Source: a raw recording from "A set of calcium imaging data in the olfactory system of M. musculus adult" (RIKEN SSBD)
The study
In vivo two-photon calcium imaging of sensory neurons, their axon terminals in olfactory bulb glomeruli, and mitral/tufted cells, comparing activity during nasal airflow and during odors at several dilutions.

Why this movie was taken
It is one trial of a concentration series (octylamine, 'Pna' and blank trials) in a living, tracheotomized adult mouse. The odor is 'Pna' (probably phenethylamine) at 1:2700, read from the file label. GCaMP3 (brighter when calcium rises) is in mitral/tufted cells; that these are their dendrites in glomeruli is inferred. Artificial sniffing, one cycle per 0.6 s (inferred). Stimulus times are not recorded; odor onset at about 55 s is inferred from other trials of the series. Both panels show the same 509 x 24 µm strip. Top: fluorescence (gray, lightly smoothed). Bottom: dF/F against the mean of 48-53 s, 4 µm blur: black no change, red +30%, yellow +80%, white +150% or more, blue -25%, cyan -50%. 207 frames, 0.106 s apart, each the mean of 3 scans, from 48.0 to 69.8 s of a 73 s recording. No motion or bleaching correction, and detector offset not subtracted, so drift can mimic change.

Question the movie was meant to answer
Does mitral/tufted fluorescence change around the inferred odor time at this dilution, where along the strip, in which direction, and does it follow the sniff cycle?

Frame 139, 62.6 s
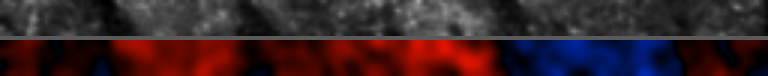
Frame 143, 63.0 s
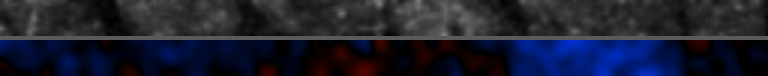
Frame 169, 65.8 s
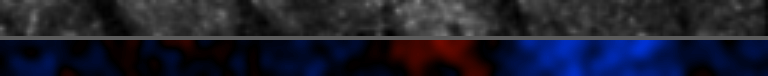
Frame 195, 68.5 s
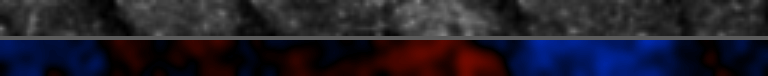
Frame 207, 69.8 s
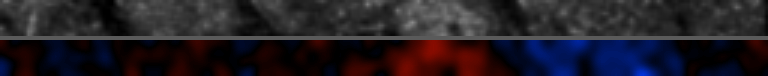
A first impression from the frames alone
The strongly excited glomerulus later loses both resting calcium and most of its airflow rhythm, while its neighbours keep cycling. Seen: after the response collapses, the wide tuft settles about 11-16% below its pre-odor mean. Its sniff swing falls from about 8% to 2-4% and barely recovers by the last frame. The deficit stops at the tuft's dim borders, and the second and central tufts still follow each sniff. Inference: odor exposure may have desensitized the receptor neurons to airflow as well as odor, which would mean the two stimuli share a transduction step in the same axons. Lasting presynaptic or local inhibition would look the same. Drift may add a few percent to the level but does not easily explain the lost rhythm. Notes on other trials mention similar undershoots at two other dilutions and a shallower one in the blank.

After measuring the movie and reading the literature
Odor-excited glomerulus stops following airflow afterwards
After one odor strongly excited one glomerulus in a mouse's smell centre (3 of 3 trials of that odor, one mouse), its output cells became dimmer than before and followed each sniff only weakly until the movie ended about 8 seconds later, while most neighbours kept following; the cause was not tested.

The test that would settle the cause, imaging the receptor axons, cannot be run here: only mitral/tufted cells were imaged. What follows separates what is seen from what is guessed.

Seen: mitral and tufted cells pulse with each sniff even without odor. In the glomerulus most excited by 'Pna', that pulse collapses after the odor in 3 of 3 Pna trials, to 0.24, 0.57 and 0.31 of its former size. These are the three lowest of 30 tuft-trials; the next is 0.86. It does not collapse after the blank (0.99) or after octylamine (1.28). All trials come from one mouse and one strip.

In this movie the level also falls, by 14% on the uncorrected scale and about 29% on the gray panel. The pulse ratio does not depend on that offset, and three ways of decoding the display give 0.23-0.26. The image shifted by at most 0.3 px. Averaging three scans leaves over five frames per sniff. The excerpt ends at 69.8 s, so recovery is unseen.

The neighbours need a narrower claim. Tufts B, C and D keep pulsing; L and F weaken late, and in Pna 1:8100 F falls to 0.55-0.67, close to the wide tuft itself. The early loss is local; the later contrast is less clean.

Lost level and lost pulse are probably one event (rho 0.93), except in the blank, where the level fell 14% with a full pulse. The blank is a poor null because the tuft responded in it.

Inferred: I favour adapted or silenced receptor neurons, at about 42%. Reduced odor responses after exposure have been attributed to the periphery (PMC4585128), and odor and airflow are stated to share a cAMP route in some receptors (PMC7198493). Several results speak against it or limit it. The loss is weakest at the strongest Pna. Odor response does not predict loss across tufts (rho -0.02). Tuft L reached +145% and then pulsed harder. Full recovery between trials is not shown, since the pulse was 15-16% before octylamine and 7-10% before each Pna trial.

Lasting inhibition inside the bulb is nearly as likely, at about 32%: two unexcited tufts lost level and pulse during Pna 1:300 and recovered promptly.

The likely source, Iwata and colleagues 2017, could not be read. The nearest opened paper, PMC4585128, reports weaker glomerular odor responses after exposure. What is left as new is that the odor-free airflow pulse also weakens, seen in one glomerulus. I class it as a new case of a known kind.

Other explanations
1. Lasting local inhibition of this glomerulus (presynaptic, or onto mitral/tufted cells), about 32%. For: tufts not excited in Pna300 show the same signature during odor and recover quickly (C -20%, rhythm 0.27-0.39; F down to -10%, rhythm 0.19-0.58); PMC8474650 finds more adaptation in bulb output than input. Against: must last 8 s, mainly in one glomerulus; the suppression in C and F could itself be receptor inhibition (PMC8059884 favours reduced glutamate drive).
2. Afterhyperpolarization or depletion inside the mitral/tufted cells, about 11%. For: loss is larger after larger responses. Against: lasts seconds; untested.
3. Indicator effect as sole cause, about 10%: lower resting calcium on GCaMP3's nonlinear curve shrinks the visible swing. For: level and rhythm are coupled. Against: blank, -14% with ratio 0.99; a fall to 0.24 looks too large (inference).
4. Focus, motion, bleaching or display, about 3%: shift ≤0.3 px, three display decodings agree, neighbours spared early. An axial shift was judged only from texture.
5. Changed airflow after odor, about 2%: tufts B, C and D cycle normally.

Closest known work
Nearest: PMC4585128 (passages read): M/T GCaMP2 glomeruli respond less after 30 s of odor, recover by about 6 min, and nerve-evoked responses are spared. Same: reduced glomerular M/T signal after odor. Left as new: the weakened response is the odor-free airflow rhythm, with a lower resting level, in one glomerulus.
PMC7198493 (passages read): odor and mechanical stimuli share a cAMP route; OMP-null receptor neurons are silenced by repeated stimuli. Differs: slices, mutants, no odor-to-airflow cross-adaptation in vivo in passages read.
PMC8059884 (passages read): M/T calcium suppression usually accompanied by lower glutamate input. Differs: odor period, not airflow coupling afterwards.
PMC8474650 (passages read): output adapts more than input; rare output glomeruli show off-activity followed by suppression or polarity switches. Differs: no airflow rhythm measure in passages read.
PMC13116878 (passages read): basal glomerular calcium depends on airflow-driven receptor firing. Differs: no post-odor loss in passages read.
PMC6597857 (passages read): sniff-locked M/T responses to clean air. Differs: no post-odor comparison.
PMC5951802 (one passage): habituation during odor.
PMC7335155, PMC3610170, PMC4219419 (passages read): no match found.

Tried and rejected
- Motion: shifts ≤0.3 px, texture kept.
- Display: gamma-removed, raw gray and colour decoding give 0.24, 0.26, 0.23; no dark clipping.
- Averaging: means of 3 scans leave about 5.6 frames per sniff, the same before and after, so cannot create a one-tuft loss. The excerpt stops at 69.8 s, so it hides final recovery. The fixed 48-53 s baseline and retained offset change the level percentage, not the ratio.
- 'Any strongly excited tuft loses rhythm': rejected (rho -0.02).
- 'Level and rhythm are two separate losses': mostly rejected (rho 0.93), blank excepted.
- Blank as a clean control: the wide tuft rose there too (+39%) and the strip reads about twice as bright, so it is a poor null.
- Another trial (file 7) could not be opened.
- In-odor rhythm of the wide tuft is about 4 times its pre-odor size, so the loss is not present during odor.

